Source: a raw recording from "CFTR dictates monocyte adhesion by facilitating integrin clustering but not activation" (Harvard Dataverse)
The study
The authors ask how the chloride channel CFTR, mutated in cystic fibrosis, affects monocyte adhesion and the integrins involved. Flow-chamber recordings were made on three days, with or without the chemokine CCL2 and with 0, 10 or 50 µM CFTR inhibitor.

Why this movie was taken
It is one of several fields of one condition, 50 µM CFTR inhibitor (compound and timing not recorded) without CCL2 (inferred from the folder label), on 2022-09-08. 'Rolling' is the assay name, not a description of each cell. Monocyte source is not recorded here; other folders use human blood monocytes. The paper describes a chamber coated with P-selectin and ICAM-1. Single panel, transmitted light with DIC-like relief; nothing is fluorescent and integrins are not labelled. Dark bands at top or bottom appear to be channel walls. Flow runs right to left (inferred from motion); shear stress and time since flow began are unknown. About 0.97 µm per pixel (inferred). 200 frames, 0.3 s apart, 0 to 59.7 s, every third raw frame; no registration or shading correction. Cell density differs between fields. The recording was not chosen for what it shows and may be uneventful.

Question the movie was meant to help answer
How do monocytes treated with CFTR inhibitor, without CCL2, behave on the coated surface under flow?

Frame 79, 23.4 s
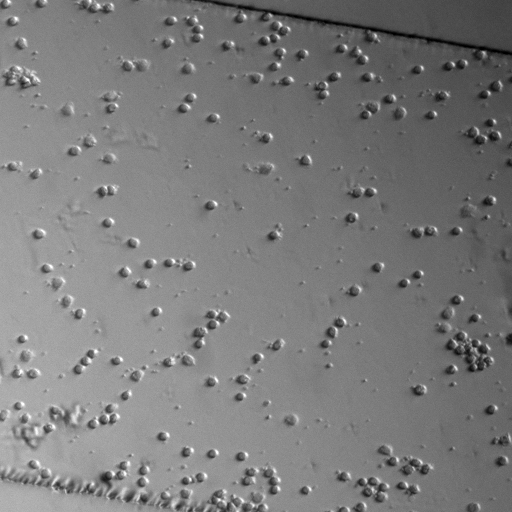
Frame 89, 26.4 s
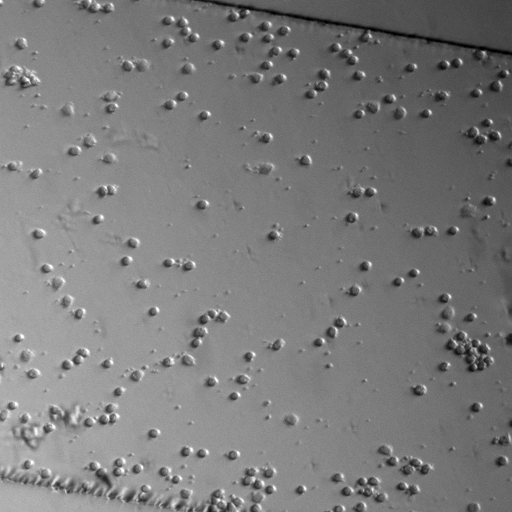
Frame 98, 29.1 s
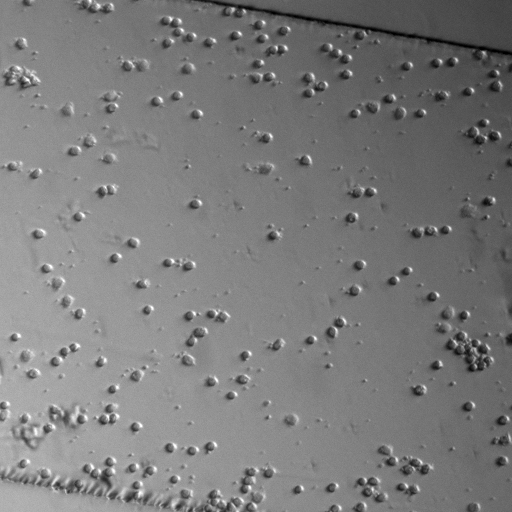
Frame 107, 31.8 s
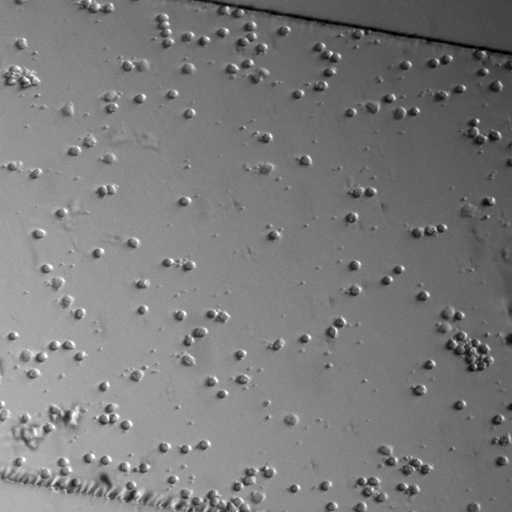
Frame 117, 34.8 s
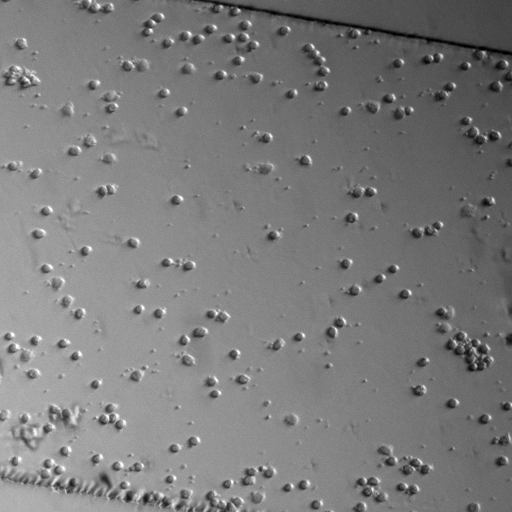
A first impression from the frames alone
A holder lets go in slow motion, creeping far below rolling speed for about 35 s. Seen: this cell keeps its place until about 23 s, then separates gradually from its particle-decorated partner. By my contact-sheet estimate it moves roughly 7 µm by 47.7 s, another 8 µm by 57.9 s and another 8 µm by 59.7 s, while the partner stays put. In several late frames (about 45-51 s) a small tip points back toward the partner. Its early speed of about 0.3 µm/s is roughly tenfold below typical rollers, and its motion accelerates. The notes describe creep lasting only seconds before loss, not this. Established: selectin-bound leukocytes can extrude membrane tethers under load. Inference: a tether or particle bridge is paying out, or a few long-lived bonds are turning over one at a time, an intermediate between arrest and rolling.

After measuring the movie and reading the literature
Held cell creeps away on a visible tail
One nearly stationary monocyte slowly pulled away downstream with a thin visible tail, then jumped free in under a third of a second, and a speck was seen fixed on the surface behind it.

One monocyte (n=1) sits downstream of a firmly held partner, with small particles between. Tracking confirms the first reader: the partner stays within about 0.1 µm while the cell moves almost 20 µm. It creeps at 0.05 µm/s from the start, reaches 0.7 µm/s near 50 s, falls to 0.34 µm/s, then jumps. Rollers have a median near 2.7 µm/s. The motion includes steps of 1.2 µm at 47.4-47.7 s and 3.7 µm at 57.9-58.2 s.

Enlargement shows a tapered tail on the upstream side from about 27-30 s. It is shorter after the first large step. A bead then stands near x=168 while the body moves about 3 µm away, and it remains after the jump. This is what a surface-held tether that slips and then fails would look like, and I put that at about 65%.

The decisive tests could not be run: there is no membrane label or receptor blockade, shear is unknown and raw frames are not available. Several measurements go against a simple tether. Between 40 and 47 s the visible tip recedes with the body, so lengthening is not shown. At the end no thread is resolved beyond the contrast of the bead itself. The bead's fixity by template is firm only from 54.6 s. It also lies within the cell's original footprint, so it may be a particle uncovered as the cell left. Only two of four steps were matched to a visible change. I made no step-size control on ordinary rollers. A roller passes close at about 20-23 s, before creep quickens; its role cannot be told.

Of 36 automatic slow-creep candidates in six movies, 19 were viewed and 3, including this cell, had a visible tail. They come from three of six movies, one of them untreated, so there is no support for an inhibitor effect. Only this cell left a fixed bead; in the untreated movie the beads left with the cell, and the third was still attached. Most slow creepers showed no tail, so the tail does not explain slow creep in general.

Subsampling could merge several steps into one, and shape change could inflate the 1.2 µm step, but neither could produce the 3.7 µm jump or the path.

The dataset abstract does not mention this; the paper was unavailable. The nearest paper opened, PMC4928115, shows neutrophil tethers on P-selectin with jumps at breaks and beads. What is left is one slow, unlabelled monocyte example, ordinary in kind. Membrane dye with selectin or β2-integrin blockade would decide what the tail and bead are.

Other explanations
1. Sticky particle or platelet link: a particle under or beside the cell held it. For: cell starts against the particle cluster; bead resembles nearby debris and was hidden under the original footprint; in NA_field_3 the beads leave with the cell. Against: tail tapers from the cell body; cluster stays. About 0.4 that the bead is a pre-existing particle; this can coexist with a tether.
2. Bond-by-bond turnover under the cell, the tail being incidental. For: most slow creepers viewed lack a visible tail; tip recedes with the body at 40-47 s. Against: tail shortening and bead separation coincide with the two largest steps. About 0.2.
3. Active crawling with a retracting rear. Against: motion close to flow direction, round body, final jump. About 0.07.
4. Close pass or collision at about 20-23 s triggered faster creep. Creep predates it; n=1, cannot tell.
5. Drift, replacement by another cell, single slip: excluded for the path.
6. CFTR inhibitor effect: no support; a similar tail occurs in 1 of 2 untreated movies opened. No rate comparison was made.

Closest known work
Nearest opened: PMC4928115 (passages). Mouse neutrophils on P-selectin, 6-10 dyn/cm²: tethers 1-30 µm, also seen unlabelled by DIC; breaks cause micro-jumps; beads (grape-like) on tethers. Same: tail, jump, beads. Differs: rolling neutrophils with several tethers, no integrin ligand. Left as new: one monocyte creeping for tens of seconds with a visible tail on a reported P-selectin + ICAM-1 surface.

PMC8230032 (passages): review; viscoelastic tether extension, jumps on anchor failure, pieces left behind; cites Schmidtke & Diamond 2000 (DIC tethers on platelets or P-selectin). Neutrophils.

PMC3656870 (passages): THP-1 tethers on VCAM-1 by AFM, with a model of tethered monocytes under shear. Force probe, different ligand.

PMC2174847 (Schmidtke & Diamond): tried, unavailable.

PMC13685610 (passages): cites Rullo 2012 on integrin anchors and actin in monocyte tethers; not found in search.

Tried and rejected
First crop was misplaced, corrected in a check. Drift, cell replacement and a single slip rejected for the path. One large shift in a check was taken as a registration failure in a clump because neighbouring samples show none. Smooth acceleration rejected: steps and a slowdown. Other6 cell (166,101) not counted: focus changes, no clear tail. Creeper counts not compared between treatments: density differs and the filter admits contacts, wall objects and one cell twice. Withdrawn on rechecking: a fixed tail tip before 47 s and a resolved thread to the bead.

Processing: every third raw frame is shown, so a 'step' may be several smaller ones within 0.3 s. Template matching on a changing shape may account for part of the 1.16 µm step, but not the 3.72 µm jump, seen directly. The picture is a single focal plane; height and thin threads are not seen. Not run: a step-size control on ordinary rollers; labelling or blockade.

